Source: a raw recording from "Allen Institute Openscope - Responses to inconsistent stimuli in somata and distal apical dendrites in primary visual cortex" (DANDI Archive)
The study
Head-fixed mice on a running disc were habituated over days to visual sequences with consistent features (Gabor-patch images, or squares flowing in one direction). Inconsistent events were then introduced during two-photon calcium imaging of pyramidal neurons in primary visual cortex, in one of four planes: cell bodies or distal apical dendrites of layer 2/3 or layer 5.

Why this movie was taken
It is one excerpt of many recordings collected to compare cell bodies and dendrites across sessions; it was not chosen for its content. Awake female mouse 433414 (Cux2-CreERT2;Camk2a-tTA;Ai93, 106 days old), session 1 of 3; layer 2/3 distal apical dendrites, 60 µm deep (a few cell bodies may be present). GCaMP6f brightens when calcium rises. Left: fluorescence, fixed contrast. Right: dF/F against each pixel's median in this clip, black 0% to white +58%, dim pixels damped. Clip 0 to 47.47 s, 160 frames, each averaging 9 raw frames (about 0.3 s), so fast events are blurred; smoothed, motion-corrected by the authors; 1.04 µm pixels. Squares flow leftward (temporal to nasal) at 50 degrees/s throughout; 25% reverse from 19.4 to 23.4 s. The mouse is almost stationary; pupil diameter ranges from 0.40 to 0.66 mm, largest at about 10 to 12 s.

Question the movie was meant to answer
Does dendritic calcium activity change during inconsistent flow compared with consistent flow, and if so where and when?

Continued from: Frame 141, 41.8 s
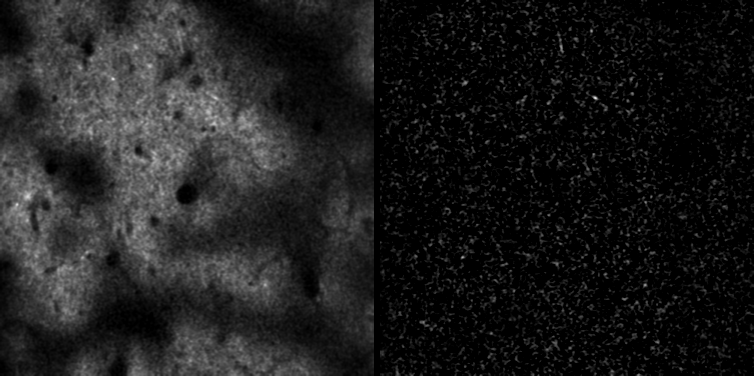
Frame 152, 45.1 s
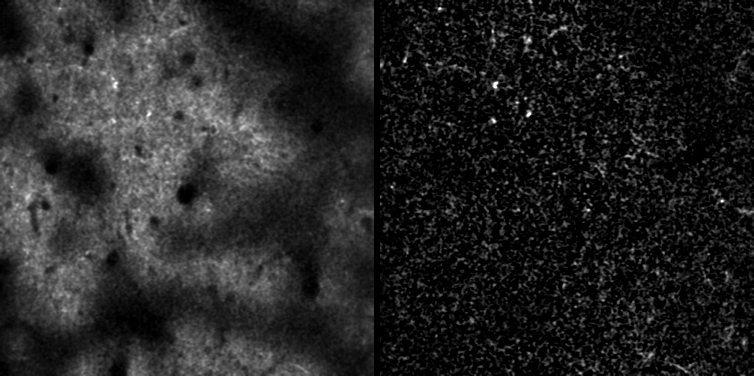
The tufts sink a little lower, then rebuild activity over about two seconds under unchanged flow. They are quietest at 42.4 s. The neuropil's weak dF/F then recovers unevenly, with a first peak at 43.3 s, and is broadest at 45.1 s, about three times its minimum, probably because many tufts each gain a little calcium.

Over this rise, small groups of tuft pieces light in turn. At 43.3 s the recurrent vertical branch at lower right is bright, with thin oblique branches to its left. A compact spot and an oblique segment above the central vessel brighten strongly at 44.5 s and are gone by 45.1 s; the spot lies where the three-armed piece lit at 10.4 and 11.9 s. At 45.1 s a cluster of spots appears in the upper left, with curved and thin branches above it. The cluster could be several spines, or one active dendrite crossing the plane repeatedly.

The changing membership most simply reflects different cells or inputs becoming active in turn, since the resting texture of the neuropil stays the same, but such a handover seen once is not evidence of a fixed sequence.

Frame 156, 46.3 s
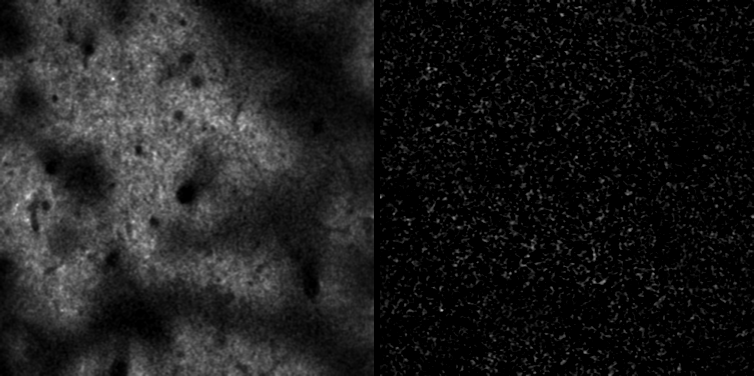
The tufts finish another bout and fall to one of their quietest states, nearly 23 s after the squares realigned. The upper-left cluster of 45.1 s had gone by 45.4 s, when a long oblique branch and several near-vertical pieces lit above the central vessel. Their length fits back-propagating or dendritic spikes better than input to single spines, but they vanished by 45.7 s.

By then a short segment beside that vessel, a spot above it and a piece near the top had taken up calcium. These are the same three that lit together at 8.7, 10.4, 12.8, 34.6, 35.8 and 40.3 s, so one dendritic group has now fired in seven joint bouts, none of them during the reversal. All three kept their places at 46.0 s, the top piece dimmer, as expected for residual calcium or continued entry.

By 46.3 s even these are gone, and the neuropil's weak dF/F has thinned to a low level, which fewer loaded tufts would explain. Such bouts and silences occur before, during and after the reversal, so this single trial shows no distinct response to it.

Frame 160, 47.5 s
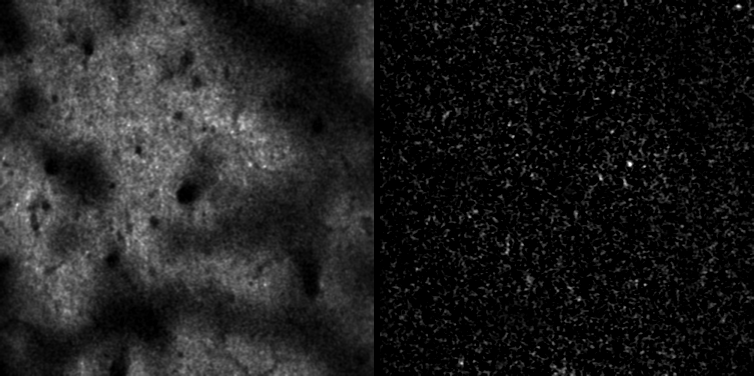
The tufts stay near silence at 46.6 and 46.9 s, then begin another small bout under unchanged consistent flow. At 47.2 s a loose cluster of micron-scale spots takes up calcium in the upper left, near the region active at 45.1 s, along with a short piece lower down. By 47.5 s the brightest of these spots has gone, but two fainter ones and the lower piece remain in place, as expected for residual calcium and GCaMP6f decay.

A compact spot to the right of the central vessel is now brightest, visible in raw fluorescence too, with two short segments below it. These could be spines or pieces of one dendrite weaving through the plane.

The clip thus ends as it began, with sparse, brief tuft activity over a low neuropil signal, now with the pupil close to its smallest. The resting texture of the neuropil matches that of the opening seconds, so no lasting focal drift separates the two. Any specific response to the reversal would need repeated trials.

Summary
Distal apical tufts of layer 2/3 pyramidal neurons form the dense neuropil here. They can gain calcium through synaptic NMDA receptors, dendritic spikes or back-propagating action potentials, which GCaMP6f alone cannot separate. Throughout, small sets of branches and micron-scale spots lit for one to a few frames; several sets recurred, and most tufts stayed near baseline.

The broad neuropil signal stepped up at 8.1 s, stayed raised to about 14 s while the pupil was widest, and was mostly lower after 21 s as the pupil narrowed. On it rode brief bouts: 5.1, 8.7, 10.4 to 10.7, 11.9, 12.8 to 13.7 and 17.9 s before the reversal; 19.7 and 20.9 s during it (19.4 to 23.4 s), with silence by 22.7 s; and 24.8, 34.6, 35.8, 37.6 to 38.8, 40.3 to 40.6 and 45.1 to 46.0 s after it.

Vessel outlines and resting neuropil texture show no lasting focal change, and the same branches reappear in place across the clip. Most bouts therefore probably reflect sparse firing or shared input, although brief sub-micron axial movements cannot be excluded.

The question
The movie answers partly, and only for large effects. The tufts showed no sustained, field-wide change while a quarter of the squares reversed. One bout, at 20.9 s and about 1.5 s in, was among the largest of the clip, but the 10.4 to 10.7 s bout under consistent flow was as large, and the field was quiet by 22.7 s with the reversal still on. In three other flow recordings compared, the reversal period held ordinary or low activity.

A brief response or one confined to few branches remains possible. An upper-right piece was clearly lit only at 19.7 and 20.9 to 21.5 s, but with so many branches some would do this by chance. The low start at 19.1 s and slow arousal change also confound a single before-and-after comparison.

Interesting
1. The hook by the central vessel, the spot above it and a piece near the top lit together in seven bouts (8.7, 10.4, 12.8, 34.6, 35.8, 40.3, 45.7 s), never in the reversal, with time courses correlated at about 0.9. Recurrence is secure. They may be branches of one cell, as expected if events fill a whole tuft (in layer 5, PMC6974354), or of neurons sharing input. Sparse labelling with volumetric imaging of tuft and soma would test it.

2. The left-edge spot, segment and lower spot lit strongly only at 20.9 and 24.8 s, 1.5 s after reversal and 1.4 s after realignment, and the left-edge spot stayed bright for up to about a second. They could signal change in either direction, or fire by chance. Confidence is low. Many reversals at randomised times, with shuffled controls, would decide.

3. The broad neuropil signal followed pupil size over seconds (correlation about 0.7 in 2 s averages). In other work noradrenergic and cholinergic axons lead dilation (PMC5105162), so arousal is a plausible cause. The link rests on one dilation and was weak or absent in three of four other recordings. More dilations and acetylcholine or noradrenaline sensors would test it.

